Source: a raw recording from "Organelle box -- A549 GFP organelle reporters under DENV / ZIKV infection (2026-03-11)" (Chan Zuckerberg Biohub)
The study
Live A549 human lung adenocarcinoma cells, each well carrying one GFP-tagged organelle marker, were imaged in 3D every 6 h on a spinning-disk confocal, in two uninfected wells, a Dengue-virus well and a Zika-virus well.

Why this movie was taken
It is one of 9 Zika fields (well D5) with the EDC4 marker, part of a collection for comparing organelle reporters across infected and uninfected wells; nobody chose it for what it shows. Left: GFP-tagged EDC4 (a P-body marker), maximum projection that may not span the cells' whole depth, gamma 0.7, fixed contrast, brightest parts can saturate. Right: label-free phase of the same field, one plane. 0.353 µm per pixel. Four frames, at 0, 6, 12 and 18 h after the first; filming began a few hours after virus was added (exact delay and dose not given). No channel reports which cells are infected. Cells can move, divide or detach unseen between frames. No correction for bleaching, drift or focus was added. Fields of one well may overlap and are not independent replicates.

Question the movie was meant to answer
In a Zika-virus-exposed well, do the level and distribution of EDC4-GFP, or the cells' number, shape and position, change over 18 h, or stay the same?

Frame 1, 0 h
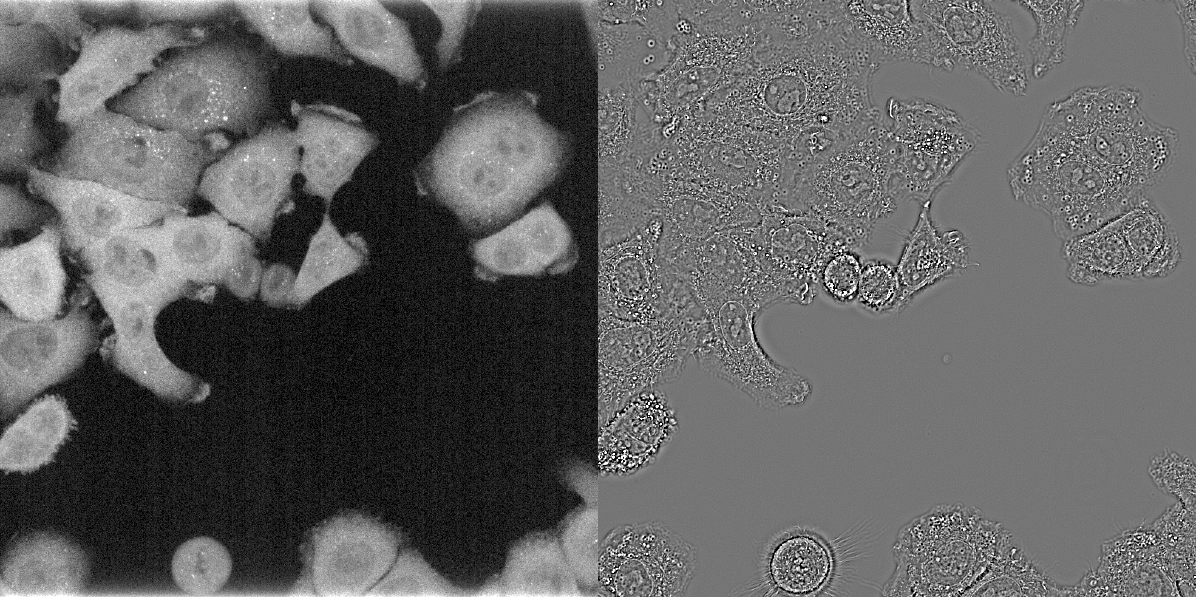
These A549 lung carcinoma cells carry GFP-tagged EDC4, a scaffold that recruits the mRNA-decapping enzyme DCP2 and its regulators and is a critical P-body component (PMC13103063). EDC4 normally exchanges between a dispersed cytoplasmic pool and P-bodies, condensates of untranslated mRNA and decay factors. Zika's RNA genome is translated and copied in the cytoplasm on ER membranes, and in other work flaviviral RNA stalls the exonuclease XRN1 and P-bodies are disrupted (PMC3939463). The experiment asks whether EDC4 or the cells shift over 18 h, though nothing here identifies infected cells.

Most EDC4 is now dispersed: it fills the cytoplasm, is lower in nuclei and lowest in what are probably nucleoli. Condensed EDC4, probably P-bodies, is richest as clusters of fine puncta in two upper cells. Single or scattered dots also appear in the oval island cell, the large isolated cell and the curved cell at the island's edge, and several faint ones in one of two small, touching round cells. Expression varies between neighbours.

The cells look healthy, spread in islands with ruffled margins and open substrate to move into. One round cell near the bottom, held by radiating retraction fibres and crossed by an EDC4-poor band, is probably in metaphase. The two small round cells are probably recent daughters, though rounding from stress is possible. No clear virus-induced damage is visible, as might be expected early after exposure.

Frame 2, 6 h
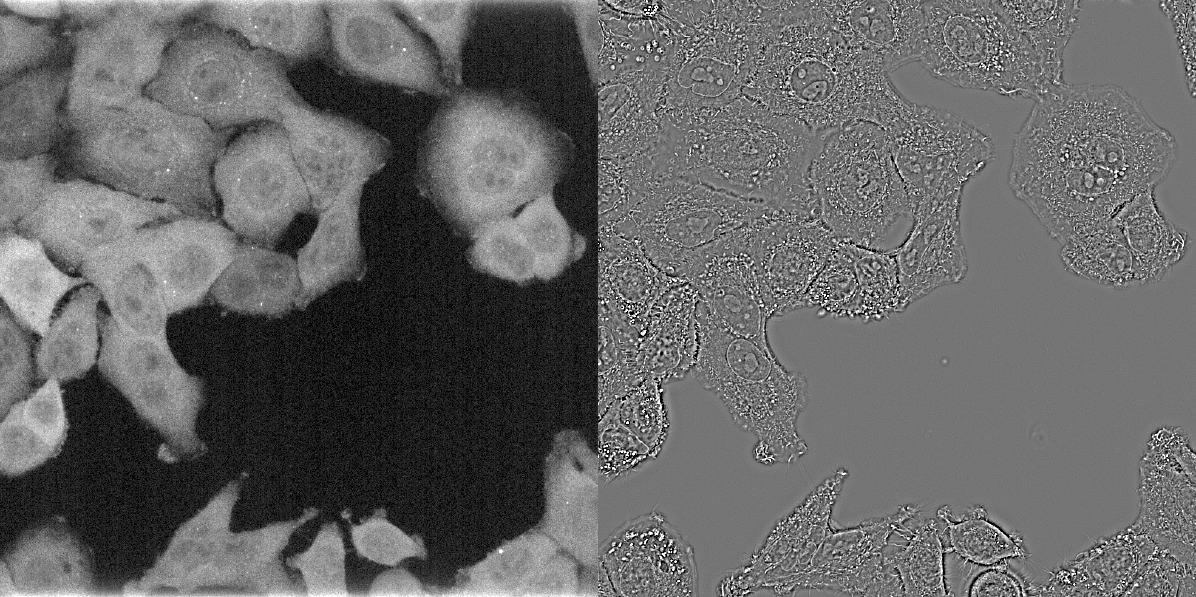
Condensed EDC4 has become scarcer in the upper cells. The topmost cell's clear puncta, probably P-bodies, have roughly halved, from about 13 to 6, and now ring the nucleus; the cell below keeps little more than one bright dot, and the curved cell's dot is gone. The small round pair now holds only one or two, and scattered single dots appear in other cells. Cytoplasmic EDC4 has meanwhile dipped by about a tenth rather than risen, so any scaffold released from the dots is too little to detect. Uninfected wells show similar dips in both dots and cytoplasmic signal over these hours, so Zika need not be the cause; relief of an early stress, more active translation, bleaching or P-bodies outside the imaged depth would also fit.

The population is still growing and moving. The two small round cells have flattened into an adjoining, EDC4-poor pair, strengthening the idea that they are daughters. The spiky body at the left, which already held two nuclei with a boundary between them, now reads clearly as two cells. The metaphase-like cell has gone and spread cells occupy its area, but their parentage cannot be traced; another round cell, perhaps mitotic, has appeared at the lower border. The curved cell stretches further into open substrate. Neighbours have spread together, narrowing gaps in the island, with no widespread rounding or detachment.

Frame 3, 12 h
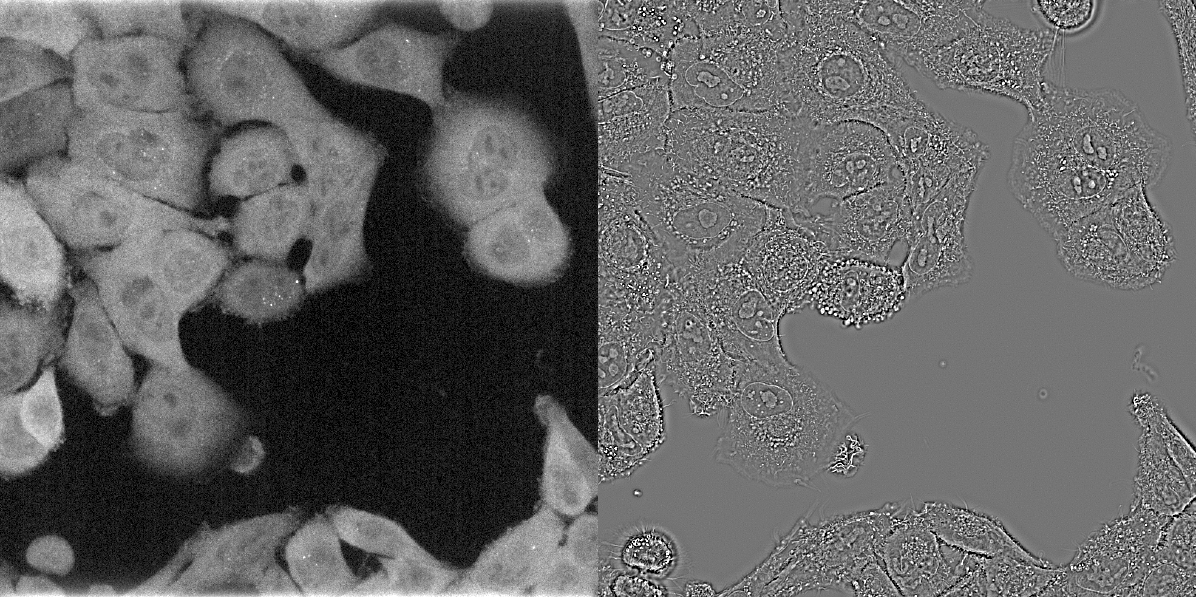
P-body assembly now differs between cells rather than falling everywhere. In the EDC4-poor pair, whose dividing boundary is no longer clear, EDC4 has condensed again, from one or two dots to a cluster of about ten, probably P-bodies; one member had carried fine dots when still round. The second upper cell regains about four dots, while the topmost cell keeps only a few. The pair's compact, blebby margin suggests stress, which can halt translation and feed mRNA into P-bodies. Renewed assembly after division, or infection, could also explain it. This weakens any reading of the 6 h loss as uniform Zika-driven dispersal. Dispersed EDC4 has meanwhile slipped to about four-fifths of its starting level.

The population keeps growing and spreading. Two cells occupy the place of the large oval cell in the island, probably its daughters. The cell that was curved and then elongated has crawled on and flattened into a broad lamella; spreading so thin probably contributes to its weaker EDC4, and the small folded EDC4-containing body at its edge is probably a ruffle like the one at its tip at 6 h, though a shed fragment is possible. The bottom cells have lost their spikes and flattened together. A round cell at the top, on retraction fibres, may be mitotic or detaching. At the lower left a round cell touches a second rounded one where one large spread cell lay, probably two daughters. Widespread damage is still absent.

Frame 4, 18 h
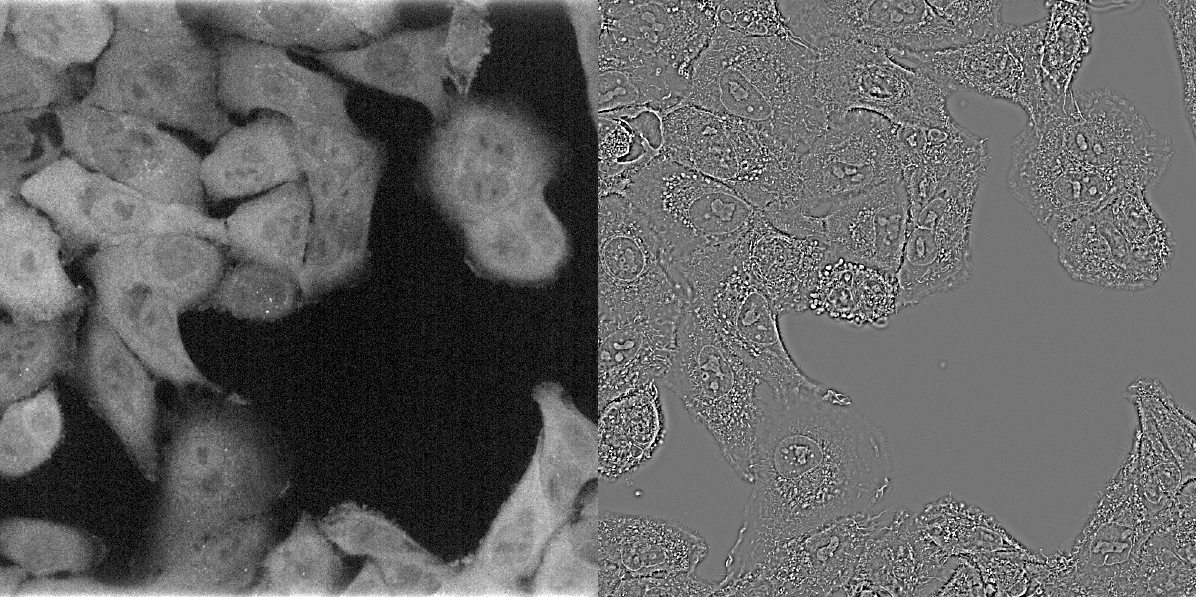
One cell at the left edge has now changed sharply. Spread and flat at 12 h, it has drawn its granular contents into a compact mass bordered by large, rounded, EDC4-poor spaces with crisp edges. Cytoplasmic vacuoles, which Zika induces from the ER in other work (PMC6971992), are probable because EDC4-containing cytoplasm surrounds and divides the spaces; gaps opened by a retracting cell remain possible. Infection is not reported here, so the cause is a guess.

EDC4 condensates persist in the compact, EDC4-poor pair as about half a dozen dots. The brightest are no brighter than before, so fewer dots need not mean fusion; some may have dissolved or lie outside the imaged depth. The pair's blebby surface has also lasted, fitting continued stress. A few dots appear in the broad lamellar cell and in another cell lower on the left edge, while the topmost cell has lost its clear ones. Assembly therefore remains cell-specific. Dispersed EDC4 has fallen again, to about three-quarters of its starting level, through loss of scaffold, thinner cells or bleaching.

The monolayer is still remodelling. The lamellar cell, whose nucleus has travelled about 50 µm in 18 h, has pulled away from its island neighbour, which now trails a pointed tail, and has reached the bottom cells. Central cells have closed gaps beside their outer neighbours, though an EDC4-poor wedge remains between the two probable daughters. Spread cells replace the lower-left rounded pair, favouring division, and a narrow, blebby cell lies near the upper round one's place. Damage is confined to single cells at 18 h.

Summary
EDC4 scaffolds the mRNA-decapping machinery and exchanges between a dispersed cytoplasmic pool and P-bodies, so its condensation can reflect how much untranslated mRNA a cell holds. In these A549 cells most EDC4 stays dispersed from 0 to 18 h, with less in nuclei, while its cytoplasmic level slips by about a quarter. At 0 h two upper cells are rich in fine puncta, probably P-bodies, and several others hold a few; by 6 h these have thinned. A compact, EDC4-poor pair, probably sisters, has fine dots in one member at 0 h, one or two dots at 6 h, about ten by 12 h and about six at 18 h. Condensation therefore follows the state of individual cells, perhaps stress or recovery from division.

The population meanwhile grows and spreads. A metaphase-like cell at 0 h is replaced by spread cells at 6 h, a large island cell by two cells at 12 h, and one cell crawls about 50 µm to join the bottom group by 18 h. Death is not widespread, but at 18 h one left-edge cell compacts beside large EDC4-poor spaces, probably vacuoles.

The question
The movie answers partly. Cytoplasmic EDC4 falls to about 89, 81 and 73% of its 0 h level at 6, 12 and 18 h. Three uninfected fields fall to 85–89%, mostly by 6 h, so part of the loss is shared and may be bleaching or cell thinning. Its distribution changes only locally: puncta fall in upper cells from 0 to 6 h, as dot density also does in the uninfected fields, then rise and partly fall in one pair. Cell-covered area grows from about 44 to 58% of the field, through spreading and probable divisions, though cells also cross the field edge. Zika's part cannot be judged: infected cells are unmarked, the comparison covers few fields and wells, dots outside the imaged depth would be missed, and 6 h gaps hide fast P-body changes.

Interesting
1. At 18 h rounded, EDC4-poor spaces with sharp phase edges surround a compacted left-edge cell that was flat at 12 h. Two other Zika fields also contain vacuolated cells at 18 h, and none was noticed in three uninfected fields. Zika induces ER-derived vacuoles in other work (PMC6971992), though gaps left by retraction are possible. Confidence is moderate for vacuoles, low for infection as cause. Membrane and ER markers with viral staining would separate these.

2. Between 6 and 18 h cytoplasmic EDC4 keeps falling by 12–17% in three Zika fields, this one included, against 2–7% in three uninfected ones. Infection could lower EDC4, but well-to-well differences in thickness, focus or bleaching could do the same. Confidence is low. Blot EDC4 and quantify it per cell beside Zika envelope staining in replicate wells.

3. The compact, EDC4-poor pair rebuilds a cluster of EDC4 dots while staying blebby (12 to 18 h). Stress may be halting translation there, but uninfected fields also contain a compact, blebby pair and EDC4-poor cells packed with bright dots, so virus is not required. Confidence is moderate for condensation, low for cause. Stain for DCP1A, G3BP1 and Zika envelope protein, and measure puromycin incorporation.

